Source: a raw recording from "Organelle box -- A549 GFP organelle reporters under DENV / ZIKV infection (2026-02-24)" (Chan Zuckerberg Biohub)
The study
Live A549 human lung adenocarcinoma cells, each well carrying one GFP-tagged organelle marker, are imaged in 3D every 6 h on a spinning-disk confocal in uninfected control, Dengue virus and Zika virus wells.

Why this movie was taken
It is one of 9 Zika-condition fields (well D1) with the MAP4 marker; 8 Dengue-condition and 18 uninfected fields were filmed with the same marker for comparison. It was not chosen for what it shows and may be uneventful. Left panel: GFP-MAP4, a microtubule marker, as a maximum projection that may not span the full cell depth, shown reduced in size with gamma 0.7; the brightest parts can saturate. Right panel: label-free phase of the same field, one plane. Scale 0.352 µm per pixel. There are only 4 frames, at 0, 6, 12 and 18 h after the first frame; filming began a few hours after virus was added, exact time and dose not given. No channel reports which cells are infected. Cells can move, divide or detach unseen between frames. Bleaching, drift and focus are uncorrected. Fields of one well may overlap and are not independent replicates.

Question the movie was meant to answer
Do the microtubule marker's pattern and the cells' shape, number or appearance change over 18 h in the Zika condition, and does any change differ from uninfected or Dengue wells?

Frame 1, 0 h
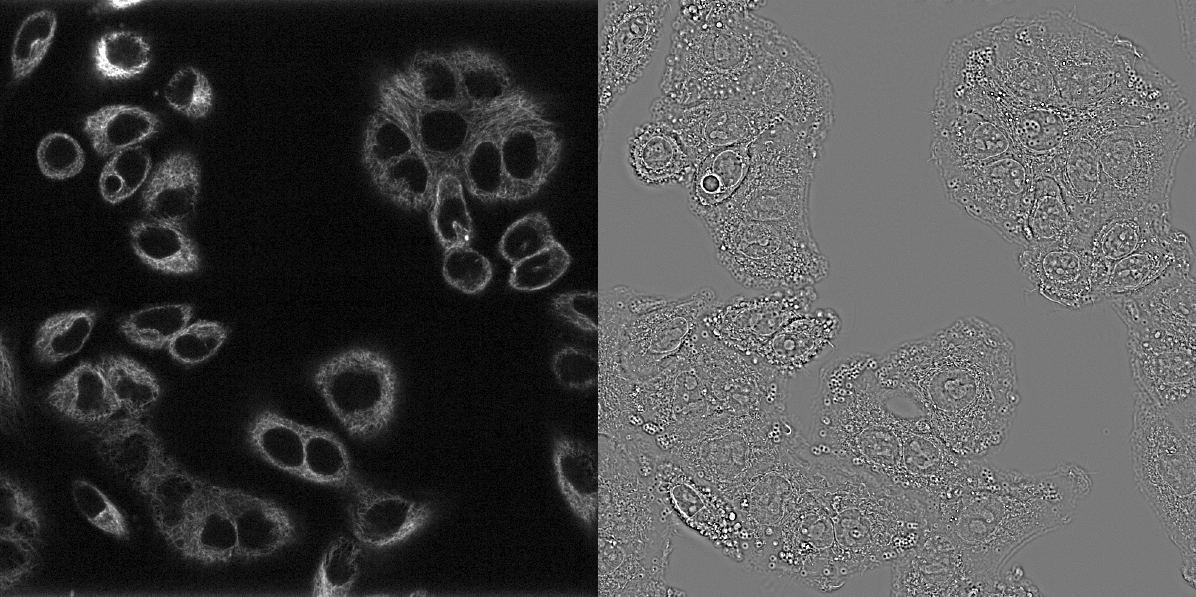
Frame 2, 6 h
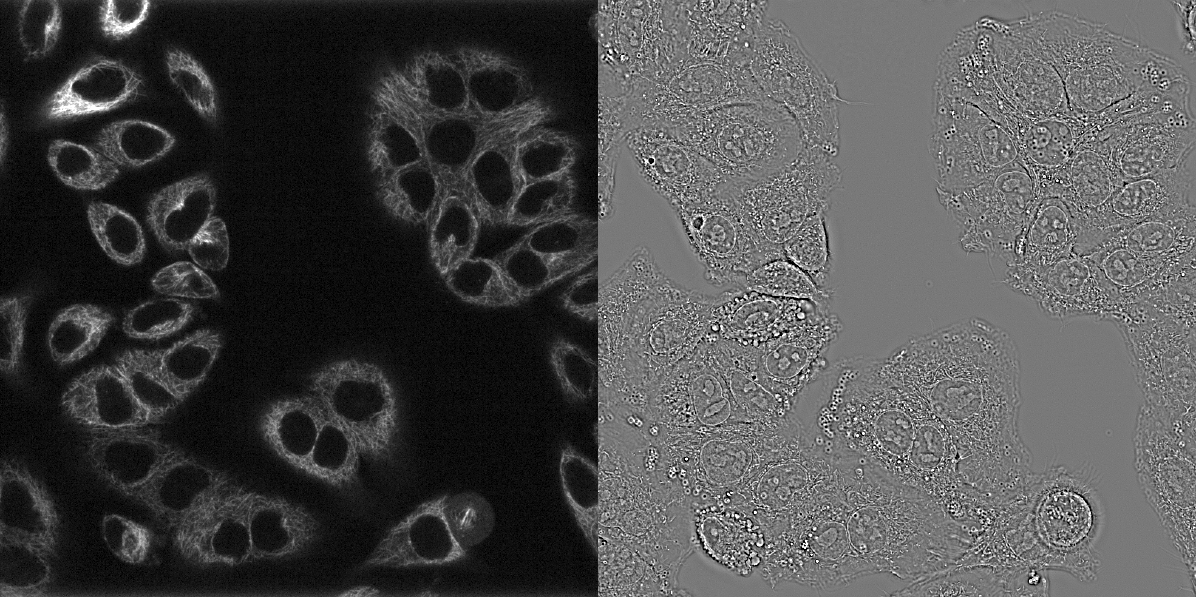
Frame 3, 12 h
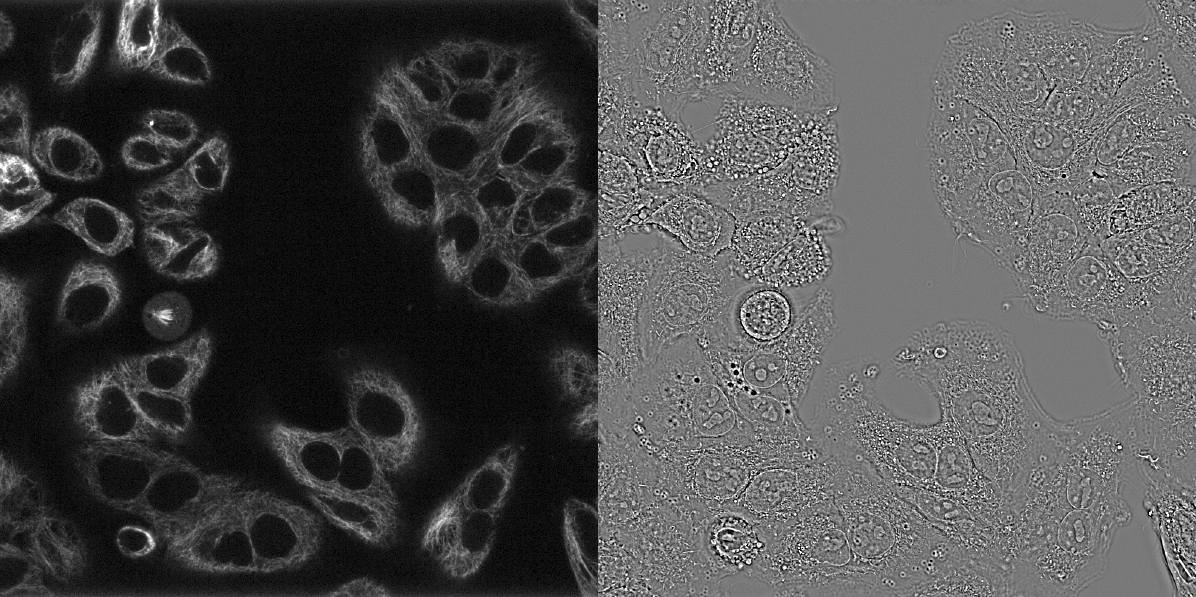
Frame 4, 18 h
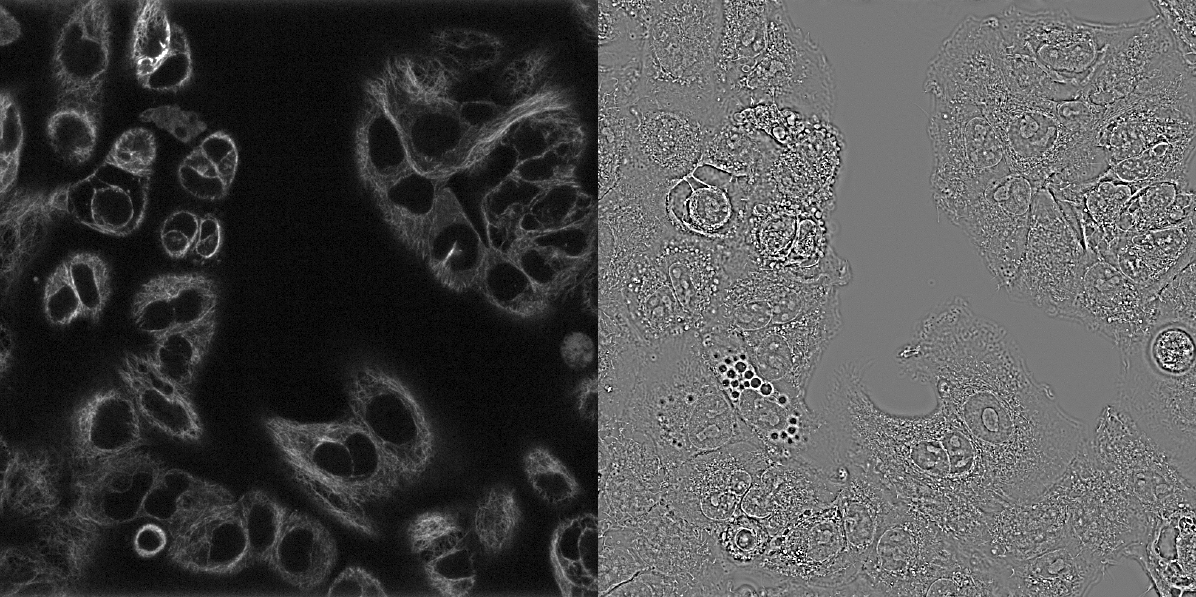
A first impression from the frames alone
A MAP4-ringed body sits in a clear space crossed by thin MAP4 strands: perinuclear vacuolation or one cell inside another. Seen: at 18 h a thin cortical MAP4 rim encloses a broad space that is clear in phase. Inside lies a round body with its own MAP4 ring, tethered by a few thin strands and topped by a small MAP4-rich lobe. At 12 h cells in this area still had ordinary meshes, so the structure formed within about 6 h. Known: Zika can swell the ER into large vacuoles, and epithelial cells can internalise neighbours into a vacuole. Inference: if the ring is the host's own perinuclear microtubule cage, the strands would be cytoplasm squeezed between fusing vacuoles. If it is an inner cell, the ring would be that cell's network, and the host nucleus should lie elsewhere, perhaps in the top lobe. The two readings predict different numbers of nuclei and membranes.

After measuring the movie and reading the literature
Clear compartments around a nucleus-sized body, Zika well
In one Zika-exposed well, one lung cell at 18 h shows a nucleus-sized round body beside large, thin-walled clear compartments, which look more like vacuoles than a swallowed cell, though gaps between cells are not excluded and the cause was not tested.

First, what could not be tested. No nuclear, membrane, ER or virus channel is shown, and there is one Zika well. The one test I could run to separate a closed vacuole from a gap between cells, local phase texture and MAP4 level, failed: an evident intercellular gap falls within the range of the chambers.

Seen: in one cell at 18 h, a round body with a thin MAP4 ring, about 14 um across, lies beside compartments that are dim in MAP4 and smoother in phase than the body. Thin MAP4 strands run from the ring to the outer wall along bright phase lines. The clear space totals 159-181 um2 when merged. Nothing comparable is seen in this area at 12 h, but the cell was not tracked. The MAP4 rim on the right has no phase wall, the strand between the compartments is dim, and the 'top lobe' is probably a neighbour.

Could the data format have made it? The MAP4 panel is a maximum projection, reduced in size and gamma-adjusted. Projection may add the right rim and top lobe from other heights and could hide openings. It cannot by itself make the phase walls along the strands, since phase is a single plane; but that plane cannot show whether the spaces close above and below. Two parallel chambers lie at frame edges, so cropping hides their surroundings.

Inferred: the body is the cell's own nucleus in a thin cytoplasmic sleeve, next to large vacuoles (0.55). Extracellular gaps are the main rival (0.25). Cell-in-cell (0.12) fits poorly, because the body is only nucleus-sized and no crescent host nucleus is seen, as in published entosis. Overlap: 0.08.

Candidate chambers occurred in 2 of 3 Zika movies (4 structures), 0 of 2 uninfected and 0 of 1 Dengue. This does not establish a Zika effect: 2 of 3 against 0 of 3 is not significant, the fields are not independent, the threshold was chosen after seeing the target, and 6 of 11 hits at the middle threshold were nuclei or gaps. A Dengue cell has MAP4 septa without clear chambers, and a small ringed body is present in the Zika field at 0 h. Viral cause: about 0.3.

The archive has no paper. The nearest opened source is a review of Zika-induced ER-derived vacuolation (PMC6971992); the original report was not available. A perinuclear microtubule cage is reported in Zika-infected A549 (PMC13288479), without giant chambers in the passages read. What would be left as new is only how a microtubule marker is arranged around such spaces, in one cell: a modest, unproven new case of a known kind. The archive's z-stack and virtual nucleus and membrane channels would be the deciding check.

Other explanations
(1) Extracellular gaps or lumens between a contracted cell and neighbours, strands being retraction fibres: 0.25. For: an ordinary-looking intercellular gap (ZIKV_4, 0 h, x462 y573) has phase SD 13.2, within the 11-25 of the chambers, and rim score 50; no right wall; the top lobe looks like a neighbour. Against: rounded outlines, foam-like walls, MAP4 envelope at left and bottom. (2) Cell-in-cell: 0.12. For: round body in a clear space; host and inner membranes cannot be resolved. Against: body only nucleus-sized, no crescent host nucleus seen, strands cross the space; PMC5624876 describes a compact inner cell in a large vacuole and a crescent outer nucleus. Edge-cut chambers do not count against it, since an inner cell could lie outside the frame. (3) Overlap of cells at different heights: 0.08. Can explain the right rim and top lobe, not phase walls along the strands. Causal rival within the leading reading: vacuoles unrelated to infection. A549 form macropinocytic vacuoles under a drug (PMC9267113); dark droplets occur in uninfected2_8; the main movie already has a round MAP4-ringed body of a few um at 0 h.

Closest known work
Nearest opened on the phenomenon: PMC6971992 (review, passages opened), which summarises Monel et al. 2017: ER-derived vacuoles in Zika-infected cells by time-lapse and electron microscopy, ending in paraptosis-like death. PMC9555206 (passages opened) names the cells as HeLa, fibroblasts and astrocytes. Same: vacuoles in a Zika culture. Differs: here A549, MAP4 label, no infection or ER marker. Monel itself, PMC5470047: tried, not in the open collection. PMC7508361 (passages opened): vacuolation by electron microscopy in Zika-infected myoblasts at 48 h. PMC13288479 (passages opened): Zika and West Nile in A549, microtubule cage around clustered replication vesicles and nucleus; same line and a perinuclear microtubule ring, but no giant clear chambers in the passages read. PMC9431523 (passages opened): Zika A549 rounding from about 24 h; no vacuoles in the passages read. PMC5624876 (passages opened): entosis in A431 and MCF7, uninfected. PMC9267113 (passages opened): drug-induced macropinocytic vacuoles in A549. Left as new, if the reading holds: only the arrangement of a microtubule marker around such spaces in Zika-exposed A549, in one cell.

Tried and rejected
Detector (phase-smooth, MAP4-dark, high rim contrast) on 6 movies x 4 frames; segments examined: Zika 278, 331, 284; uninfected 267, 152; Dengue 249. Rim above 55: 3 hits, all Zika 18 h, but two are the target itself and one is ZIKV_4, so 2 structures. Rim above 50: 11 hits (Zika 9, uninfected 1, Dengue 1). By eye in the montage 5 hits are candidate chambers (4 structures) and 6 are not: nuclei in main 0 h, main 6 h, Dengue 6 h and uninfected 12 h, and gap or cell edge in ZIKV_6 6 h and 18 h. Rim above 45: 43 hits, including 12 uninfected and 4 Dengue; of the top 24 shown, most are nuclei. The detector is therefore not specific; its threshold was set after seeing the target and reading was not blind. It also misses chambers that are textured or low in contrast, so zeros in controls are weak. Texture and MAP4 level as vacuole-versus-gap test: failed. DENV_8 18 h (x270 y50) has a strongly septated MAP4 pattern whose phase shows nuclear outlines, not clear chambers: MAP4 septa alone are not Zika-specific. Main x215 y235 has rings and septa but granular phase; not counted.

